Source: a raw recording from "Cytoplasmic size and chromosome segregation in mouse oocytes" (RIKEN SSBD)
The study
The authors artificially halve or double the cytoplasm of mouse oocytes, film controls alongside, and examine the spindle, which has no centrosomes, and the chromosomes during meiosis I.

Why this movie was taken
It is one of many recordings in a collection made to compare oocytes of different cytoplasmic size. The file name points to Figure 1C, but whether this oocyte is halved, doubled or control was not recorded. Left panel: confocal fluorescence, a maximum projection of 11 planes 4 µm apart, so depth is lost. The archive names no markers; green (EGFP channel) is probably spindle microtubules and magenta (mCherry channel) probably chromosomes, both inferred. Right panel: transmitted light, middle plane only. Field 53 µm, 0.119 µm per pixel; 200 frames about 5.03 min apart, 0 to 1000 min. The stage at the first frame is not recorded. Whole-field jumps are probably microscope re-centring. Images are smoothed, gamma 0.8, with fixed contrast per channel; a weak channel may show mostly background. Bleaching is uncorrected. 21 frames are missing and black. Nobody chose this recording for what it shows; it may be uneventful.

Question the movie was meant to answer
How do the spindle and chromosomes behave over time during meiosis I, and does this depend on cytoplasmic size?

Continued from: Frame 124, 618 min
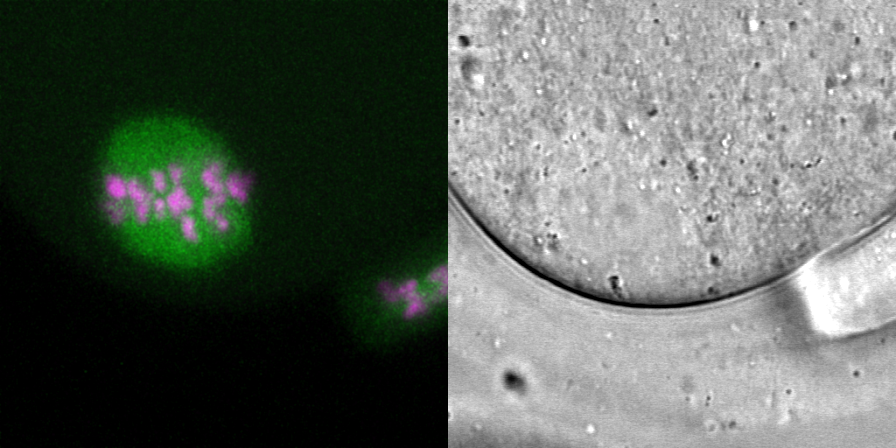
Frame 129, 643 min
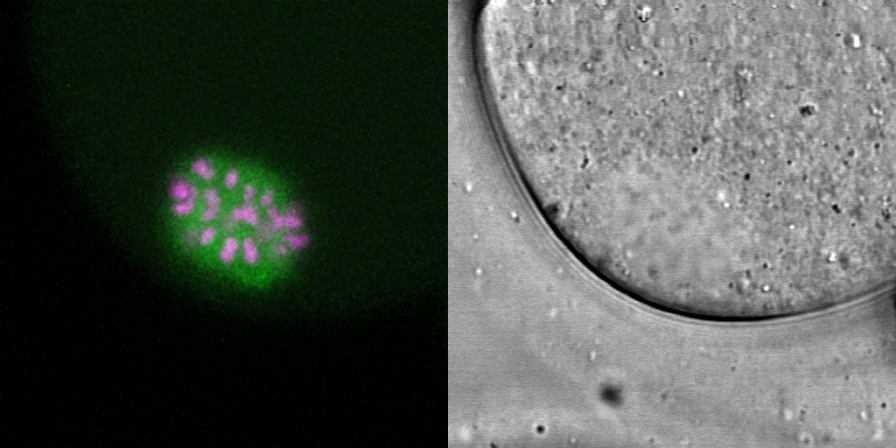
The egg is holding its presumed dyads on a broad meiosis II spindle, which appears to be tipping in depth rather than progressing to anaphase. The equatorial band persisted at 623 min, then opened into an oval by 628 to 633 min. At 643 min about 15 separate bodies spread over roughly 17 by 13 µm. Meanwhile the microtubule mass shortened in projection from about 18 to 15 µm, leaving its clearest chromosome-free cap on the cortex-facing side. Shortening as the band opens favours a partly face-on view of a plate. Many bodies appearing together in the middle plane of transmitted light also fit this, though some real dispersal is possible. The band at 618 min therefore probably owed more to edge-on viewing than to rapid congression.

The spindle still lies about 3–4 µm from the cortex, so there is no clear migration. Actin-driven spindle rotation or rolling of the whole egg could cause the tilt; the outline and polar body shift too, with the polar body almost leaving the field.

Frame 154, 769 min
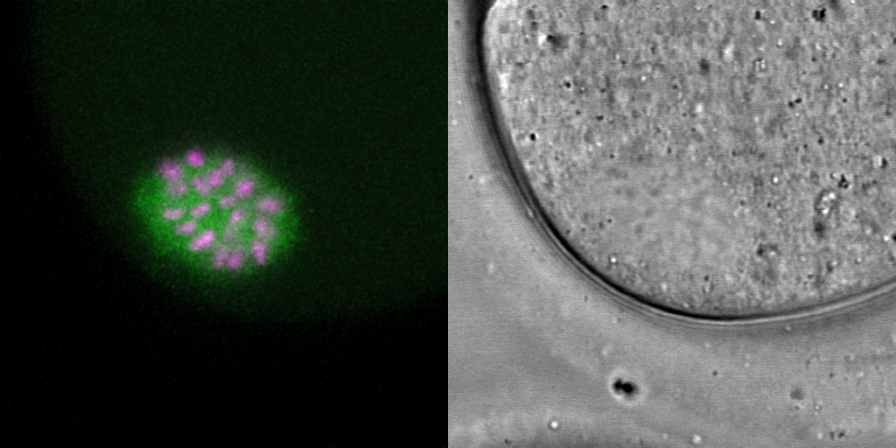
The egg is holding its meiosis II spindle without separating sister chromatids, consistent with metaphase II arrest. At about 683 min the spindle presented its chromosomes most nearly face-on. About 20 bodies, the number of dyads expected, were distinguishable in projection, and many lay together in the middle plane of transmitted light, some fanned outward like chromosome arms in a rosette. This strengthens the tilted-plate reading at 643 min, although dyads scattered over a rounded spindle are not excluded, and the count cannot establish correct segregation.

By 769 min chromosomes spread over roughly 14 by 14 µm, while microtubules reach beyond them at two opposite flanks and the mass has lengthened to about 20 µm. The axis has probably tipped partly back into the viewing plane. The spindle remains about 3 µm from the cortex.

In other work, Emi2, maintained by Mos–MAPK, restrains APC/C until fertilization; that probably explains this stasis. The polar body has left the field, so its fate is unknown.

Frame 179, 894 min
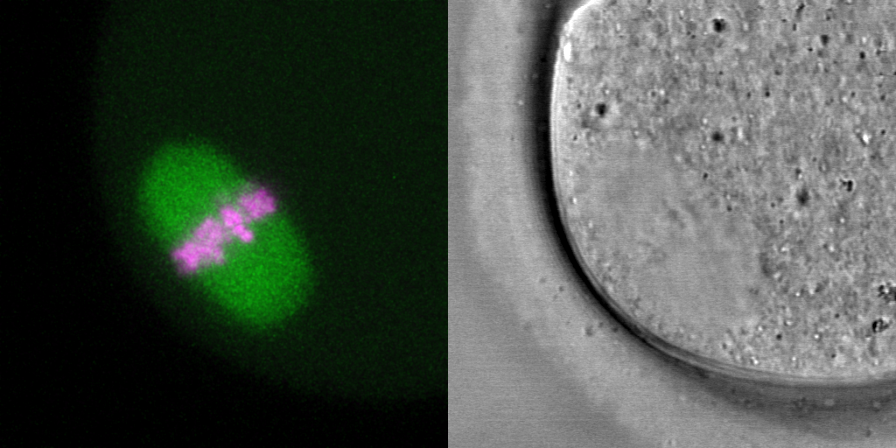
The egg now shows a clear metaphase II spindle, with its presumed dyads on one plate and no separation of sister chromatids. The open chromosome oval persisted to 789 min, became a band about 9–10 µm thick by 809 min, and is now about 4–5 µm thick. The plate stayed roughly 14 µm wide while the spindle's projected length grew from about 19 to 24 µm, mostly by 854 min. A face-on disc turning edge-on fits this best, favouring the tilted plate at 769 min over dyads scattered through a rounded spindle. The last thinning could still be tilt, because small angles thicken a wide disc noticeably; some congression is possible.

Microtubule brightness within the spindle hardly changed, while the total signal grew with its visible area. That fits an already assembled spindle turning into view better than new polymer.

The axis then swung another 20° or so after 854 min and lies roughly parallel to the cortex, 3–5 µm away. Cortical actin or rolling of the egg could drive this, so the cortex-pointing axis inferred at 618 min did not last. Continued stasis fits Emi2-dependent arrest.

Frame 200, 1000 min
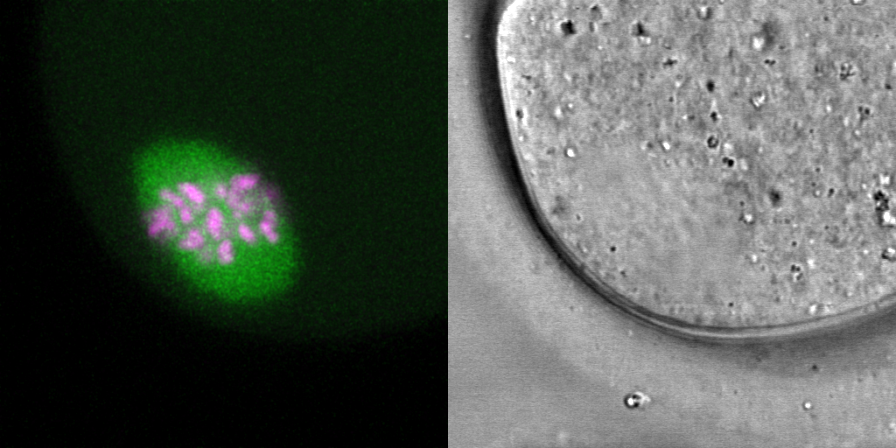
The egg ends the recording still holding its presumed dyads on a bipolar meiosis II spindle, with no sign that sister chromatids have separated into two sets. The plate loosened slightly at 915 min and was again a band about 4–5 µm thick at 930 to 945 min. By 985 min it had opened into a field of about 15 separate bodies, now roughly 15 by 11 µm.

The spindle's projected length fell from about 24.5 to 22 µm, nearly all of it after 980 min. A wide disc tipping some 30–40° in depth would produce roughly that combined opening and shortening, so the spindle has probably tilted again. Partial loss of alignment as the arrested egg ages remains possible.

The axis has kept its heading roughly parallel to the cortex, a few micrometres away, so rotation around the arrested spindle continues without net migration. Persistence for about eight hours after the first spindle's bridge disappeared supports metaphase II arrest, probably through Emi2. The egg still extends beyond the field, so its size class rests only on the curvature seen before anaphase.

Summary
The mouse oocyte divides without centrosomes: organizing centres and chromatin probably nucleate microtubules, motors sort them into a bipolar spindle, and APC/C activation lets homologues part. The nuclear envelope broke down between 15 and 20 min. Microtubules appeared as separate patches beside the chromatin at 20–30 min, merged by 35 min and grew into a ball with bivalents over its surface. The ball elongated between 226 and 246 min, the bivalents formed a belt by 251 min, and a barrel spindle about 30 µm long stood by 291 min. It later shortened to about 25 µm and rocked in place, while the belt repeatedly opened and closed, largely through tilting, until probable metaphase at 422 min.

Homologues separated within 5 min, by 427 min, and reached about 35 µm apart at 447 min. A spindle nearly parallel to the cortex raised two bulges; one merged into the egg by 462 min and the other became the polar body. The microtubule bridge was a trace by 508 min and gone by 523 min, when the egg was already assembling its meiosis II spindle. Chromosomes then stayed on that spindle, whose projected length and plate changed mainly by tilt, without sister separation through 1000 min, as expected of metaphase II arrest.

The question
This movie partly answers how spindle and chromosomes behave, and does not answer whether cytoplasmic size matters. Frames at 20–291 min show ball-to-barrel assembly, those at 251–422 min show slow, incomplete alignment, and those at 427–462 min show rapid separation and asymmetric division. Anaphase began nearly seven hours after envelope breakdown, with no laggard visible in projection, although depth loss could hide one and correct segregation was not counted.

The egg exceeds the field and its size class is unrecorded. The curvature of its visible third suggests a diameter near 75–80 µm, the usual 70–80 µm of mouse oocytes (PMC4728387) rather than about 60 or 97 µm for a halved or doubled volume, so it is probably normal-sized. One oocyte cannot tie its loose belt or anaphase timing to volume. Checkpoint activity was not measured.

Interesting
Asymmetry emerged during cytokinesis. With the spindle nearly parallel to the cortex, two bulges formed (432–457 min) before one merged back and the spindle came to lie steeply across the boundary, leaving a polar body about 38 µm wide in the middle plane. Another oocyte in this collection showed two bulges over a parallel spindle, then a steep one. Meiosis II eggs also make two protrusions, one of which becomes the polar body after rotation (PMC6168559). Cytokinesis may correct a poorly oriented spindle. The sequence is clear, the mechanism uncertain. Three-dimensional imaging of actin and myosin, with local inhibition of either bulge, would test it.

The meiosis II spindle was narrower, about 13 µm against 16–18 µm, but at about 24 µm nearly as long as the metaphase I spindle at 417–422 min. Halved chromatin or meiosis II regulation could narrow it. I am moderately sure, because depth is lost. Full-depth measurement after removing chromatin or cytoplasm would separate these.

The polar body's chromosomes spread from about 12 to 33 µm by 593 min, with microtubules alongside, after clustering at 538 min. Attempted spindle function or passive stretching by cell flattening could do this. The spread is clear, its cause a guess. Kinetochore labelling and nocodazole added after the bridge disappears would distinguish them.

